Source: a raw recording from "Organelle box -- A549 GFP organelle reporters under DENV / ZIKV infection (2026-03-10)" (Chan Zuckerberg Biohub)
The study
Live human A549 lung adenocarcinoma cells, each well carrying one GFP-tagged organelle marker (NPM1, H2BC21, ACTB, SLC3A2 or G3BP1), were imaged in 3D every 6 h on a spinning-disk confocal, in two uninfected wells, one dengue-infected well and one Zika-infected well.

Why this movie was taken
It is one field of many in a collection following organelle markers over time with and without virus. With this marker there are 16 Zika fields (well D1), 8 dengue fields (C1) and 32 uninfected fields (A1, B1). Fields of one well may overlap and are not independent replicates. This field is from D1, to which Zika virus was added; no channel shows which cells are infected, and the dose is not given. Left: GFP-tagged NPM1, a nucleolus marker, as a maximum projection that may not span the whole cell depth; gamma 0.7, fixed contrast, brightest parts can saturate. Right: label-free phase, one plane. 0.353 µm per pixel. Only 4 frames, at 0, 6, 12 and 18 h after the first, which was taken a few hours after virus addition. Cells can move, divide or detach unseen between frames. Bleaching, drift and focus are uncorrected.

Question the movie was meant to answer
Do the NPM1 signal, the nuclei or the cells' appearance change over 18 h in the Zika well, and if so how and when?

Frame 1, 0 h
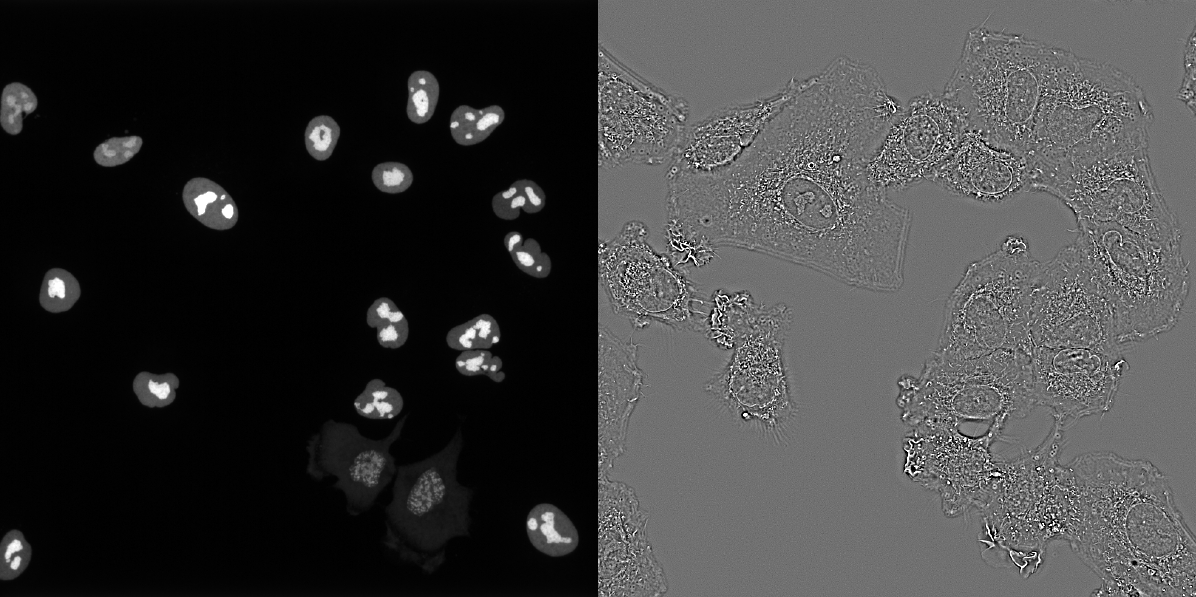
The nucleolus is where these A549 cells make ribosomal RNA and assemble ribosomal subunits. NPM1 builds its outer granular component, a liquid-like condensate that persists while ribosome production continues, and exchanges with a dilute nucleoplasmic pool. Zika replicates its RNA on ER membranes, but in neural progenitors and neurons its infection weakens nucleolar NPM1, and in neurons capsid protein enters nucleoli [PMC5709411]. The experiment asks whether infection disturbs NPM1, the nucleus or the whole cell.

A few hours after virus addition, most cells keep the normal arrangement. In about 15 nuclei NPM1 is concentrated in one to several irregular, lobed nucleoli, roughly four- to eightfold above the nucleoplasmic pool, with little in the cytoplasm, which argues against general nucleolar stress. Two further nuclei, in nearby cells, hold fainter nucleoli only about twice as bright as a strong nucleoplasmic pool; tag expression or weaker partitioning could explain them. Several nuclei are already indented or lobed, so these features are part of the starting state. The cells are mostly spread and attached, in patches separated by bare substrate.

Two neighbouring cells differ: their NPM1 is split into many small foci in unusually small nuclei and also fills the cytoplasm. They are probably sister cells rebuilding nucleoli after mitosis, although both are already well spread; an uninfected field of the same experiment contains a similar pair, so the pattern needs no virus. Stress or an early viral effect is not excluded, and infection cannot be assigned to any cell here.

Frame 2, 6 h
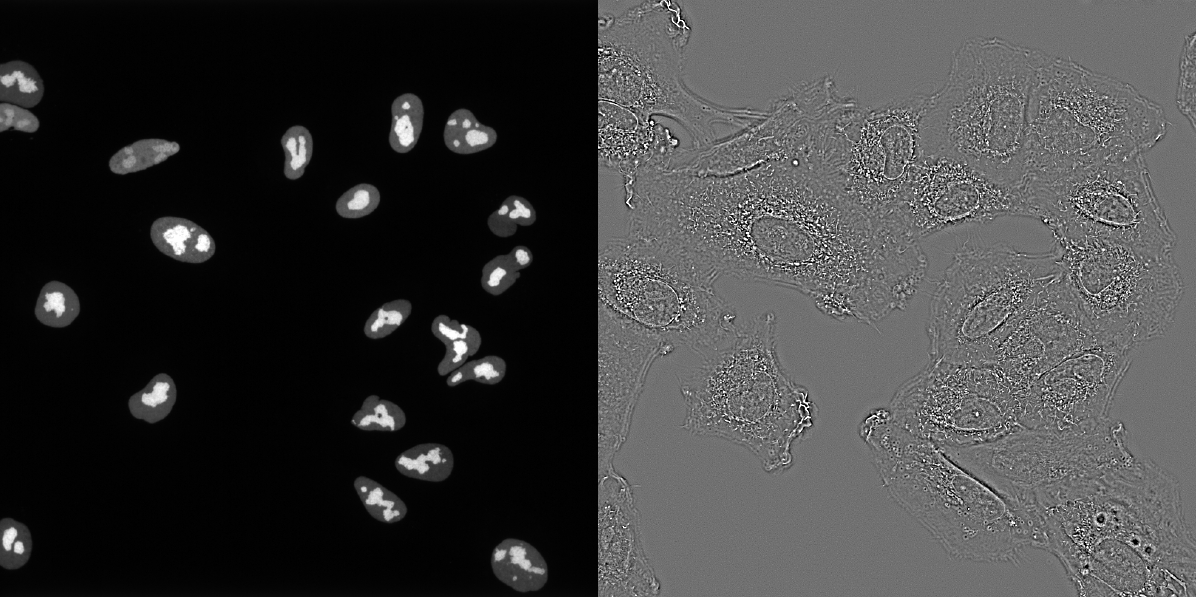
The two unusual neighbours have recovered a normal nucleolar arrangement. The two nuclei now in their place hold a few connected, lobed nucleoli, have grown from about 110 and 130 to 165 and 190 µm², and the cytoplasmic NPM1 is no longer visible. This favours the post-mitotic reading: daughter nuclei re-import NPM1 while small prenucleolar assemblies give way to nucleoli around active rDNA. Their division was not seen, so recovery from transient stress remains possible, but lasting viral disruption is now unlikely.

Elsewhere NPM1 stays in nucleoli above the nucleoplasmic pool, least sharply in the two cells that began that way. Individual nucleoli change outline, one from a ring to a U shape, as expected for liquid-like condensates in nuclei that also turn and deform. Two adjoining, already irregular nuclei are now more deeply lobed or pinched, but uninfected cells of this line also carry lobed nuclei, so this cannot be attributed to virus.

The cells remain attached and have shifted and spread, with no obvious rounding or loss. One cell contains several round, dark bodies, of which at least one was already present at 0 h; Zika can cause vacuolation, but so can ordinary endocytic or lipid storage activity.

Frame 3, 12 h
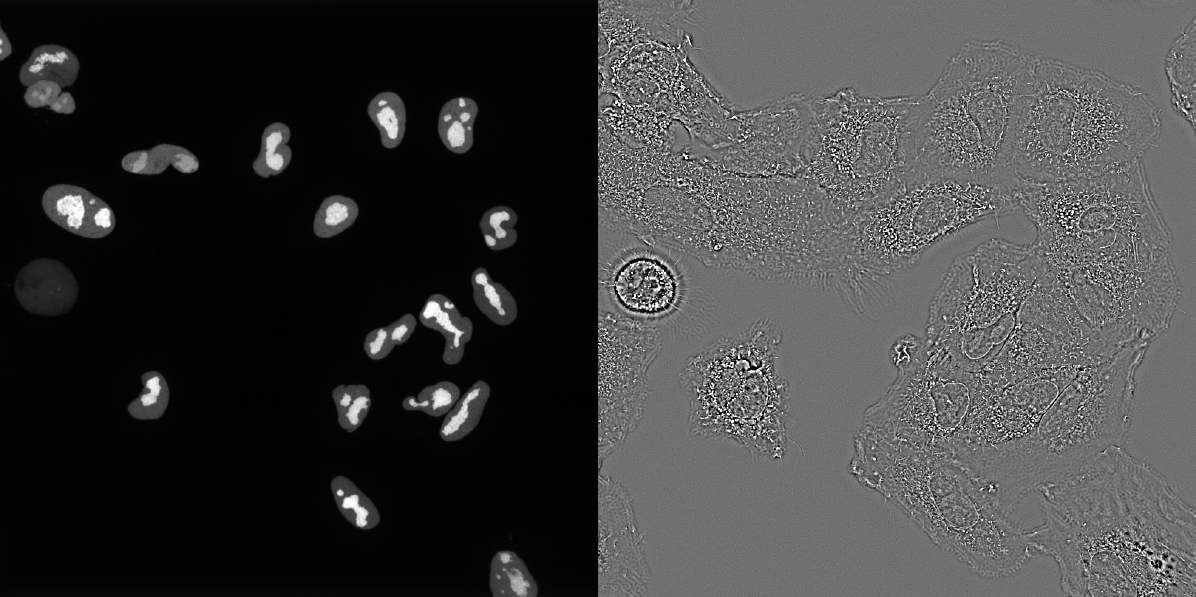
One cell has most likely entered mitosis. A flat cell that had one compact nucleolus at 6 h is now a sphere filled with weak, nearly even NPM1 and no nucleolus beyond one tiny bright spot. When CDK1 shuts off rRNA transcription and the nuclear envelope opens, NPM1 disperses like this, and an uninfected field holds a similar round cell. A dying or detaching cell could also round up, but this one looks smooth and intact.

In the other cells NPM1 stays nucleolar, so general nucleolar stress is still absent. What has changed is nuclear shape: several nuclei are newly bent, kidney-shaped or pinched into two lobes, each sometimes holding its own nucleolus. Zika replication sites are known to gather on one side of the nucleus in A549 cells, enclosed with it by a microtubule cage [PMC13288479], and might indent it, but crowding, migration and the irregular starting shapes could explain this too.

The isolated cell shows the first swollen compartments: a rounded, sharply outlined bubble and a crescent without NPM1 sit against one end of its newly bent nucleus, where none was visible at 6 h. This could be early ER or endosomal swelling. The cell with round, dark bodies, probably the same one, now contains more of them, of unknown identity.

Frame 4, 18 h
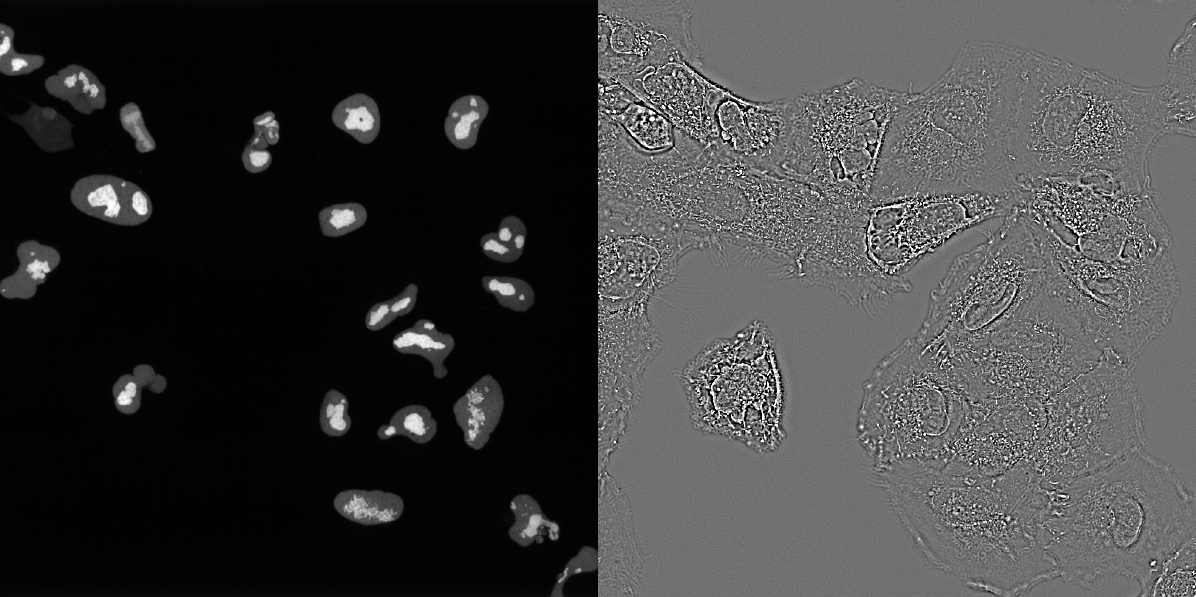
Large, sharply outlined compartments without NPM1, first hinted at in the isolated cell at 12 h, now fill parts of several cells, and some nuclei beside them are deforming. In the isolated cell, whose spread area has hardly changed since 12 h, the nucleus has grown two rounded buds without nucleoli. In an upper vacuolated cell, the kidney-shaped nucleus has become one round lobe plus a cluster of small ones, and in a cell partly out of view a thin nucleus bends as a crescent around a large round body. Zika is known to cause ER-derived vacuolation [PMC6971992], so swollen membranes pressing on nuclei are plausible, but infection is unmarked and general stress could do this too. One cell keeps an almost unlobed nucleus while its compartments lie at the opposite pole; conversely, other lobed nuclei, one with a ruffled cluster of small NPM1-rich lobes, lie in cells without clear compartments.

Most nuclei, even misshapen ones, still concentrate NPM1 in nucleoli, so rRNA synthesis has probably not stopped generally. Two lower nuclei have exchanged compact nucleoli for granular, broken-up ones while enlarging to about 235 and 285 µm², which favours approaching mitosis over local nucleolar stress. A compact, granular upper-left cell holds dim NPM1 throughout and only one small round brighter body, perhaps because it is dying.

The rounded cell has gone; a spread cell with a two-lobed, nucleolar nucleus lies there. It may be a daughter, but no second daughter is visible, so return to interphase without division, or another cell moving in, is possible.

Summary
A549 nucleoli make ribosomes, and NPM1 forms their outer condensate, so its arrangement reports nucleolar activity and mitotic state. At 0 h most nuclei held compact, lobed nucleoli. Two neighbouring cells instead had many small NPM1 foci and cytoplasmic NPM1; by 6 h the nuclei in their place had normal nucleoli, which fits rebuilding after an unseen division, and an uninfected field holds a similar pair. At 12 h one cell was round with dispersed NPM1, most likely in mitosis, several nuclei had become bent or pinched, and the isolated cell showed a first swollen compartment against its nucleus. By 18 h the rounded cell was gone and one spread cell with nucleolar NPM1 lay there. Several cells had large, sharp-edged compartments without NPM1, some beside budded, lobed or crescent nuclei. Zika-driven ER swelling could do this, but so could other stress. Most cells stayed attached and kept NPM1 in nucleoli, which argues against a general shutdown of rRNA synthesis. Two enlarged nuclei had granular nucleoli, and one compact cell held dim, dispersed NPM1.

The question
Partly answered. The cells' appearance and nuclei do change: extra nuclear bending and a first compartment appear at 12 h, and prominent compartments with budded nuclei at 18 h, compared with spread cells at 0 and 6 h. About seven of 17 well-framed nuclei are strongly non-convex at 18 h, against about three at 12 h and almost none earlier. Two other Zika fields checked also gain lobed nuclei with time; two uninfected fields show no clear gain and no such compartments, although each contains lobed nuclei from the start. NPM1 shows no uniform change. It remains nucleolar in most cells; the exceptions at 0 and 12 h look mitotic or post-mitotic, the granular pair at 18 h is probably nearing mitosis, and the dim cell is unresolved. The timing is compatible with published A549 infections, where rounding starts at about 24 h [PMC9431523], but whether Zika causes any of this cannot be told: infection is unmarked, few fields were compared and fields of one well are not independent. Six-hour gaps leave onset and order uncertain.

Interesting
1. The two granular nucleoli at 18 h probably belong to the same two cells that were rebuilding nucleoli at 0 h. Along the likeliest tracks their nuclei more than double in projected area, from about 110 and 130 to 235 and 285 µm², as expected if sisters near their next mitosis together; shared stress is the alternative. Confidence is moderate, because tracking crosses long gaps. Test: image every 10 minutes with a cell-cycle reporter and measure nascent rRNA.

2. Nuclear buds without nucleoli lie beside compartments in the isolated cell, where a bubble already touched the bent nucleus at 12 h. Swollen membranes may deform the nucleus locally: a cell whose compartments sit at the far pole keeps an almost unlobed nucleus. Yet several lobed nuclei have no visible compartment in the phase plane, so the association is only partial and the cause uncertain. Test: label ER, endolysosomes, lamin and DNA in 3D, stain viral envelope protein or double-stranded RNA, and score all uninfected fields alike.

3. Vacuolated cells sit beside cells of ordinary appearance at 18 h, perhaps reflecting uneven infection or different stages of it. Confidence in the variation is high, in its cause low. Test: use a live infection reporter, or stain viral antigen after imaging, and score each cell.

